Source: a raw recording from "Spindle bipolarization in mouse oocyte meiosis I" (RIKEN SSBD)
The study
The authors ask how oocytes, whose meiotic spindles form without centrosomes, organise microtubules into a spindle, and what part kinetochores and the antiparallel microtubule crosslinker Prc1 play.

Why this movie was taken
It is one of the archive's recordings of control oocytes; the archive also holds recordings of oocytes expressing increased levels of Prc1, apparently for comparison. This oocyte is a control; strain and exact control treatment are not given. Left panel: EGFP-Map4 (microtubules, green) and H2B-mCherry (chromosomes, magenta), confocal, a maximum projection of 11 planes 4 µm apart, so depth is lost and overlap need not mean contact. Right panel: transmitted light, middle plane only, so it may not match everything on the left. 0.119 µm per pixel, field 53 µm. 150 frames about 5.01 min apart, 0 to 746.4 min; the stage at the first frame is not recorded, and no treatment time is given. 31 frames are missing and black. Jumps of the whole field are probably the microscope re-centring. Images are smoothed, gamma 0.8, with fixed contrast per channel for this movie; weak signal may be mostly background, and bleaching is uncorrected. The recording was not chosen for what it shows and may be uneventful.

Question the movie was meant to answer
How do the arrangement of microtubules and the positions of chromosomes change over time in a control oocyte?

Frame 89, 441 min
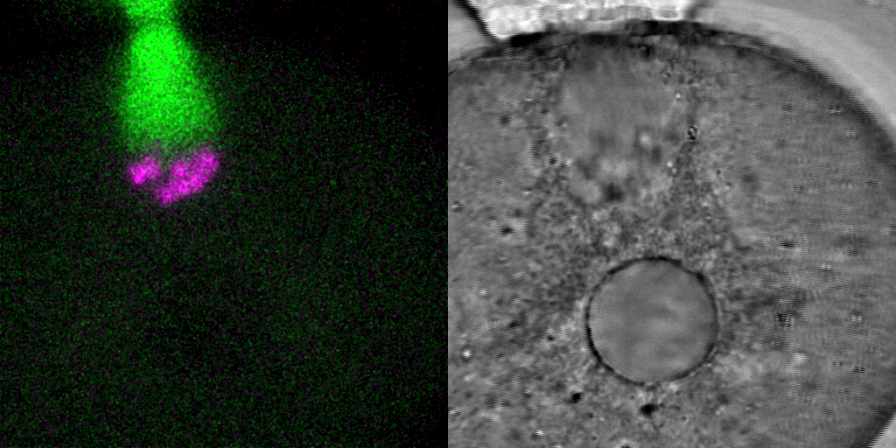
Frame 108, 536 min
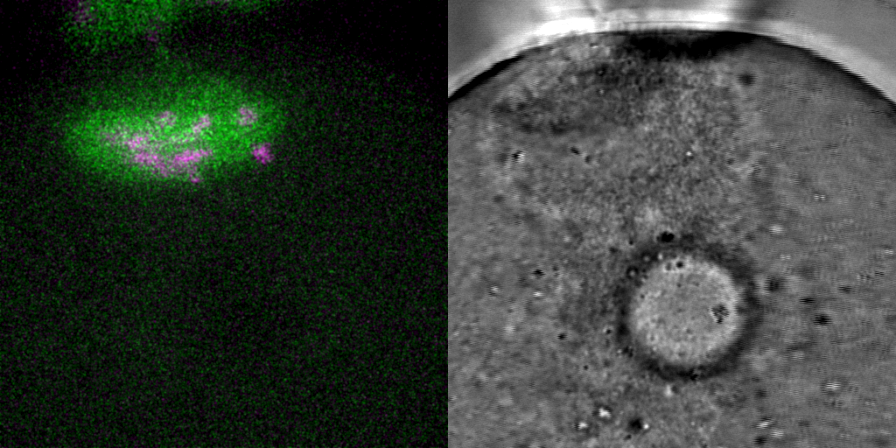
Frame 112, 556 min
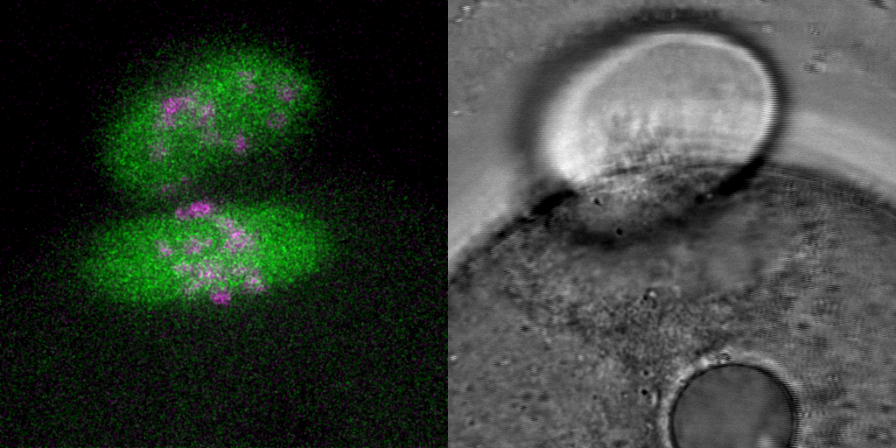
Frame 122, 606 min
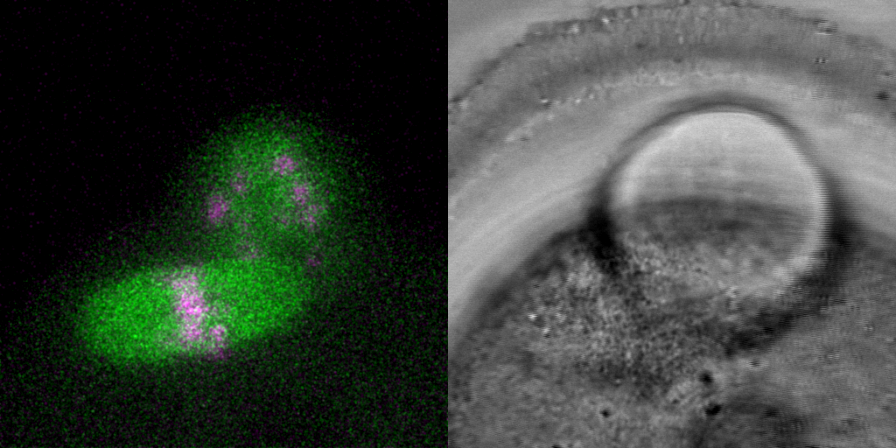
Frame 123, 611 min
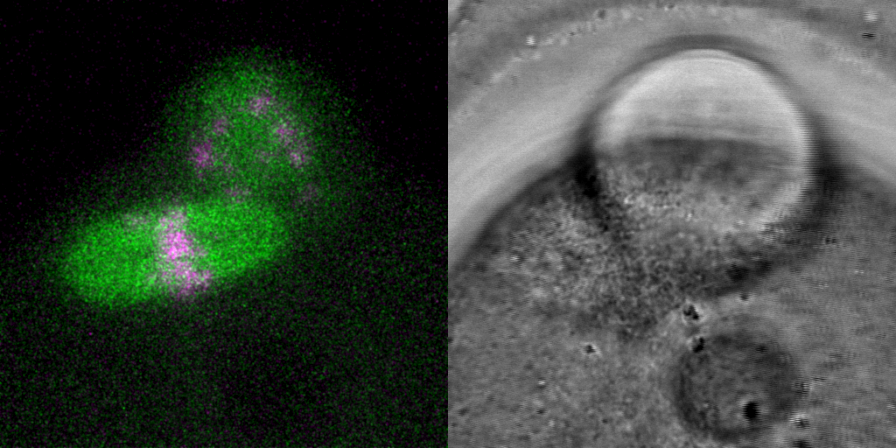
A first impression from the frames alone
The meiosis II spindle axis follows the long dimension of the retained chromatin plate. Seen: after anaphase I the retained chromosomes form a compact curved plate about 10 µm wide. From about 506 min it bends and spreads to about 17 µm, and the new Map4 mass appears along the same direction, at right angles to the old spindle. At 536 min the chromosomes lie in streaks along the new axis, then gather to its middle. Inference: an elongated chromatin template close to the cortex could give microtubule growth a ready-made axis, which would explain why there was no long ball phase as in meiosis I, where chromosomes were spread over a sphere. Alternatives: leftover midzone polymer, higher starting Cdk1 activity, cortical cues, or the growing spindle spreading the plate rather than the reverse.

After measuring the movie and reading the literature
Egg's second spindle lines up with chromosome plate
In one mouse egg, after the first polar body was thrown off, the chromosomes left behind stretched out sideways as a new spindle formed along the same line; the movie cannot show which came first, and earlier work suggests that the spindle stretches the chromosomes rather than the reverse.

The decisive test, whether the plate spreads before Map4 aligns, could not be settled, and repetition could not be tested: the finding rests on 1 chromosome set in 1 oocyte. The only other movie never leaves metaphase I.

Seen: after anaphase I the retained chromosomes pack into a curved plate about 9 um across at the base of the old spindle cone. From frame 102 (about 506 min) the plate bends and lengthens to about 16 um by frame 106, and by 108 a new spindle lies along nearly the same direction, at right angles to the meiosis I spindle. Total H2B is steady and three thresholds agree, so the spreading is real.

Untested: cause. Map4 averaged over the plate seemed to rise before spreading, but on the half facing away from the cone it stays flat through frame 99 and rises only at 102, as lengthening begins. Frames 100 and 101 are missing. At 102 Map4 there is two to three times higher while the plate is about 9% longer, which leans toward microtubules acting first; the distinct transverse Map4 layer at 105-106, after most of the spreading, leans the other way.

Geometry does not help. Depth is lost, and a roughly disc-like plate seen edge-on (inference) would match any in-plane spindle axis, so projection alone could produce the agreement. The cortex above runs at 6-13 degrees, the spindle at 7-12 degrees. Plate, cortex and the normal to the old spindle coincide.

The literature favours the opposite mechanism. Tracking in six mouse oocytes showed chromosomes most tightly gathered at interkinesis, then moving in parallel toward the poles at prometaphase II, some up to 15 um, before congressing (PMC6680117). The streaks, outliers and later gathering here fit that. A growing spindle spreading the plate is the likeliest reading, at about 0.65.

The missing ball phase also has a published account: the source paper reports a bipolar MII spindle within about 0.1 h of MII entry and shows that MII cytoplasm makes bipolar spindles round MI chromosomes in 10 of 10 fused oocytes (PMC7253481). In the companion Prc1 movie an elongated array forms early with no anaphase plate, but three of five early frames are loosely aligned with the chromatin and Map4 foci flank the nucleus first, so it decides little.

What is left as new is narrow and untested: whether plate shape biases which in-plane direction wins. Faster 3D imaging, or nocodazole before spreading, could decide it.

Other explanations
1. Plate shape as template for the axis: about 0.12. For: axes agree within about 10 deg by 104-106; distinct transverse Map4 layer follows most spreading. Against: a roughly disc-like plate (inferred) seen edge-on matches any in-plane spindle axis in projection, so agreement is weak evidence; the plate was 12-20 deg off at 102-103; MII cytoplasm gives bipolar spindles round MI chromosomes in 10/10 fused oocytes (PMC7253481), so a plate is not required. The Prc1 movie (1 oocyte, meiosis I) gives mixed evidence: Map4 and chromatin axes differ by 28, 78, 88, 39 and 29 deg in frames 9-13, three of five being loosely aligned, with chromatin aspect only 1.1-1.5 and Map4 foci already flanking the nucleus.
2. Cortical or polar body geometry sets the axis: about 0.15, possibly alongside the main explanation. For: cortex tangent 6-13 deg, spindle 7-12 deg; metaphase II spindles are held parallel to the cortex (PMC8448345). Against: assembly begins about 15 um deep. Cortex, plate and the normal to the old spindle coincide, so this oocyte cannot separate them.
3. Leftover midzone polymer swings round: about 0.05. Cone and transverse array coexist at 105-106 while the cone fades, which looks like replacement, though tubulin may be reused.
4. Artefact: about 0.03 for the spreading itself. H2B total is constant and three thresholds agree. Projection could, however, produce the apparent match of axes, because depth is lost.

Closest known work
Nearest, PMC6680117 (opened): same stage and species; chromosomes compact at interkinesis, then move parallel to one another toward both poles at prometaphase II (up to 15 um) before congressing. Same: spreading along the spindle axis, then gathering at its middle. Differs: in the passages read it does not ask what selects the axis. Left as new: only the untested idea that plate shape picks the axis.
PMC7253481 (opened): source paper; attributes rapid MII bipolarity to cytoplasm.
PMC8448345 (opened): metaphase II spindle actively kept parallel to cortex; not about its assembly.
PMC2556383 (opened): TPX2 accumulates to MII and is needed for MII spindle assembly; no axis analysis in passages read.
PMC3246454 (opened): bipolar spindles assemble around round RCC1 beads in frog extract, so elongated chromatin is not required there; its reference list names Gaetz 2006 and Dinarina 2009 on chromatin arrangement and spindle shape, not opened, leads only.
PMC2664963 (not opened, abstract): DNA beads form bipolar spindles in mouse eggs without kinetochores.

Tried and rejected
Map4 rising on the plate before it spreads (frames 94-99): withdrawn after the far-half control stayed flat. Disc-limited Map4 moments were unreliable before 105 because the old cone dominates. Whole-object spindle axes for frames 117-150 merge oocyte and polar body signal and were not used. Cortex fits before frame 102 are distorted by the polar body. The polar body's Map4 mass was also elongated, at 28 and 24 deg in frames 112-113 (aspect 2.15, 1.78), but its chromatin was partly off field beforehand, so it was not a usable second test. The Prc1 movie has no anaphase by frame 148. Searches on chromatin geometry returned no openable direct test.

